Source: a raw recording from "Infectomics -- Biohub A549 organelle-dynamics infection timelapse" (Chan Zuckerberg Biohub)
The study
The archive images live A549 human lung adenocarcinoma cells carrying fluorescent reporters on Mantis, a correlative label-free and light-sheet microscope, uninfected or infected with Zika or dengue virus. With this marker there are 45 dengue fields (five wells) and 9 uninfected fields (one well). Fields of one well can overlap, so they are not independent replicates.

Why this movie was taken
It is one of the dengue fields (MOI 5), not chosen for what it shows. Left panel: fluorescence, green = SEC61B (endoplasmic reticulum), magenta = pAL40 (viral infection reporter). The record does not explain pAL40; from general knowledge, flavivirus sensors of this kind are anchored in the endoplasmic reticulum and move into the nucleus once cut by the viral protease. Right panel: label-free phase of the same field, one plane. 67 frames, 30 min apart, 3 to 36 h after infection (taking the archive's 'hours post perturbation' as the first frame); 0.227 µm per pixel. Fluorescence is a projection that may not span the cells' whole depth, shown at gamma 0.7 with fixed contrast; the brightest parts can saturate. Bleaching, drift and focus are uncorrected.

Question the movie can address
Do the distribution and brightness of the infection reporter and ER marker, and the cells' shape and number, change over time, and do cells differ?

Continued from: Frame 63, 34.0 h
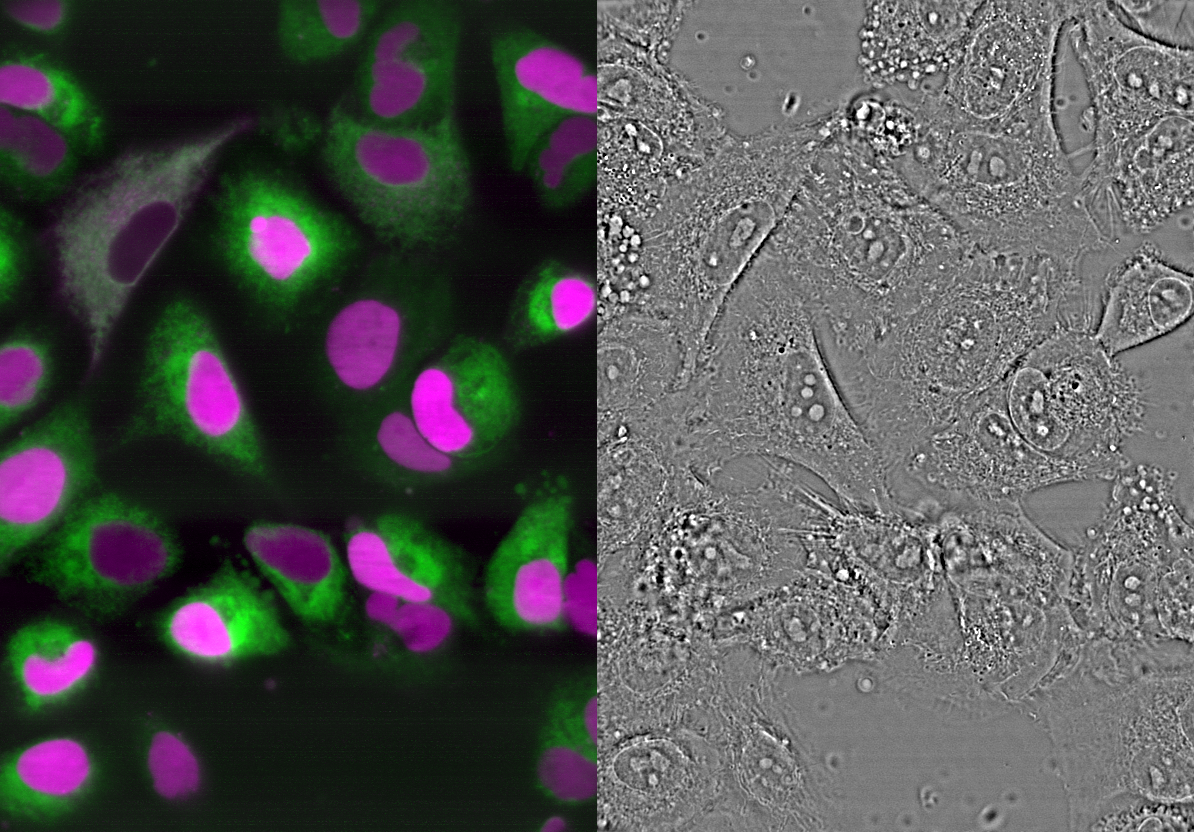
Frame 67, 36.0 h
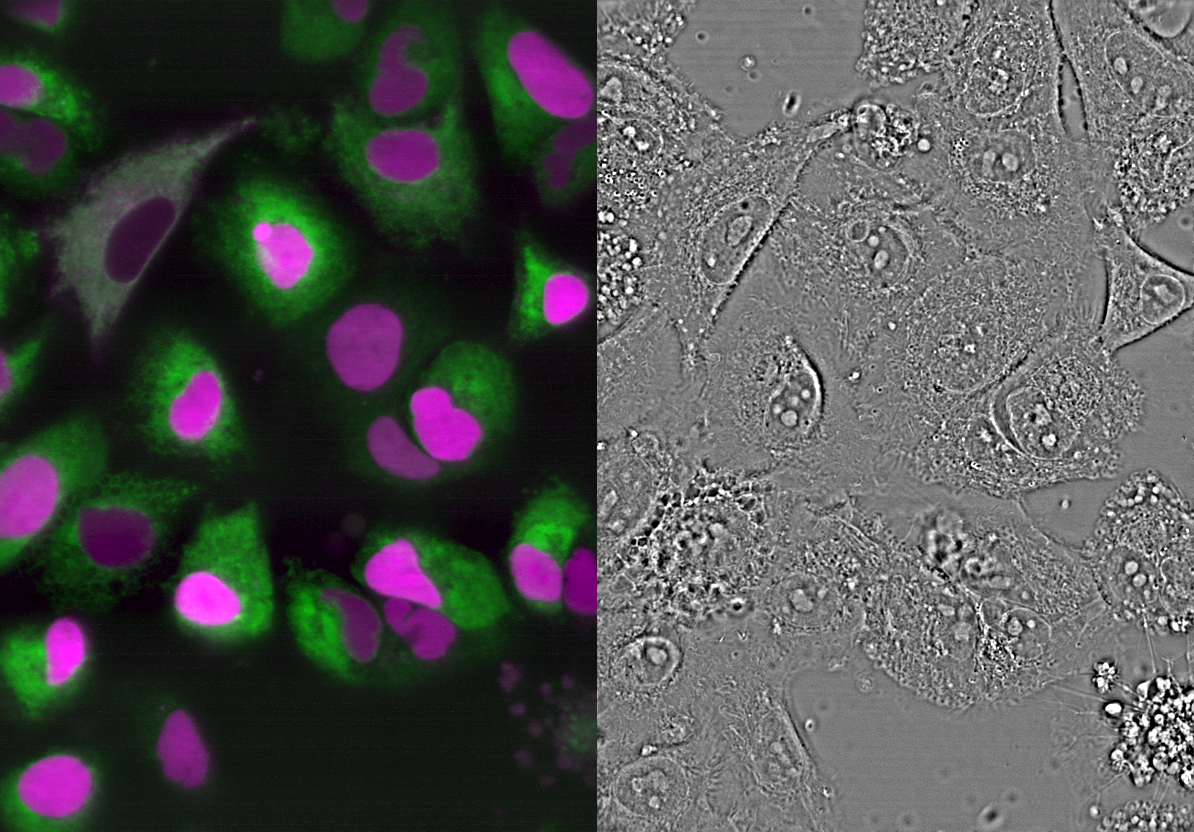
A cell at the lower right edge dies quickly, possibly with an adjoining one. It is spread at 34.0 h; at 34.5 h two compact pAL40-positive nuclei lie side by side in a contracted, blebbing mass, and by 35.0 h this is a refractile vesicle cluster with faint SEC61B and scattered pAL40 bodies. This apoptosis-like breakup again loses nuclear reporter soon after collapse, and the nuclear pAL40 had been moderate, so signal strength still does not predict death.

The dim cell left behind becomes honeycombed by 35.0 h, with SEC61B lacy around vacuoles by 36.0 h, probably stress or processing of the adjacent corpse. Its migrating partner respreads in the lower-edge cluster, where its SEC61B region dents its nucleus; both stay low in nuclear pAL40.

The suspected entotic cell flattens and loses its vacuoles without being internalised, favouring overlap. The left dark-nucleus cell still excludes pAL40, while its sister's cytoplasm keeps clearing. To 36 h, every cell seen dying had a pAL40-positive nucleus and the dark sister neither dies nor forms an SEC61B patch, but among positive cells neither patch nor brightness says when death comes.

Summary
Dengue builds its proteins at the ER, so an ER-anchored reporter cut by the viral protease should move to the nucleus. At 3 h these A549 cells are flat, with SEC61B spread through the cytoplasm and pAL40 mostly in puncta. From about 6.5 to 15 h pAL40 fills most nuclei, at different times in different cells. Cells divide often until about 20 h, including reporter-filled ones at 13.5–17 h, and daughter nuclei regain pAL40 within about an hour, probably by re-import; afterwards only one probable division is seen, at 27 h. Other nuclei fill without dividing: the large left cell's about fivefold between 9.5 and 16.5 h, and one of two dark-nucleus sisters only from about 28–30 h; its sister stays dark to 36 h. From about 17 h SEC61B gathers into movable patches beside indented nuclei. Deaths are scattered: the large left cell (21 h), probably an upper-right edge cell (22 h), an upper cell (29.5 h), a lower-edge cell (30.5 h) and at least one at the lower right (34.5–35 h). All had pAL40-positive nuclei, yet most intensely positive cells remain spread at 36 h.

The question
Largely answered. Nuclear pAL40 rises between 3 and 15 h and persists to 36 h, while cells differ in timing and amount. The same filling occurs in two other dengue wells but not in three fields of the one uninfected well, so it goes with infection; a similar sensor needs active dengue protease (PMC9640912). Puncta thin in uninfected cells too, so their loss is not evidence of cleavage. SEC61B changes from a broad network toward patches in many pAL40-positive cells (compare 3, 21.5 and 27 h); the dark-nucleus sisters and the uninfected cells examined lack comparably dense ones. A general change in SEC61B brightness is not established, because bleaching and focus are uncorrected. Division and movement into view leave more nuclei at 21.5 h than at 3 h, before further deaths; the uninfected fields checked keep dividing late and fill in, without a comparable clear breakup. One uninfected well and no viral stain mean that patches and deaths cannot be firmly assigned to dengue, nor cleavage proved in any one cell.

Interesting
1. Two sisters born at 4.5 h diverge: one moves pAL40 into its nucleus after about 28–30 h, the other never does. Shared inheritance argues against a difference in reporter; late infection of one sister, or slow protease build-up, is more likely. Staining NS3 and double-stranded RNA after filming, with a protease-dead reporter alongside, would separate these.

2. SEC61B patches circle the nucleus and dent it (most clearly 25.5–27.5 h), and occur in dim as well as bright pAL40-positive cells, but not in the dark sisters. They may be the perinuclear replication compartments into which flaviviruses concentrate ER; those form without microtubules (PMC10754076), whereas ordinary centrosomal ER should not. Label centrosomes and viral RNA, depolymerise microtubules briefly, and compare uninfected cells.

3. A small SEC61B-rimmed body lies beside one daughter nucleus by about 12 h, two hours after its mother divided. It fills with pAL40 in step with that nucleus from about 14.5 h and persists to 36 h. This is probably a micronucleus with an import-competent envelope that stays intact for at least 20 h. In other work dengue protease cleaves STING, depending on haplotype (PMC7354927), so a rupture might go unsensed. DNA, lamin and cGAS staining, and micronucleus counts in infected and uninfected cells, would test this.

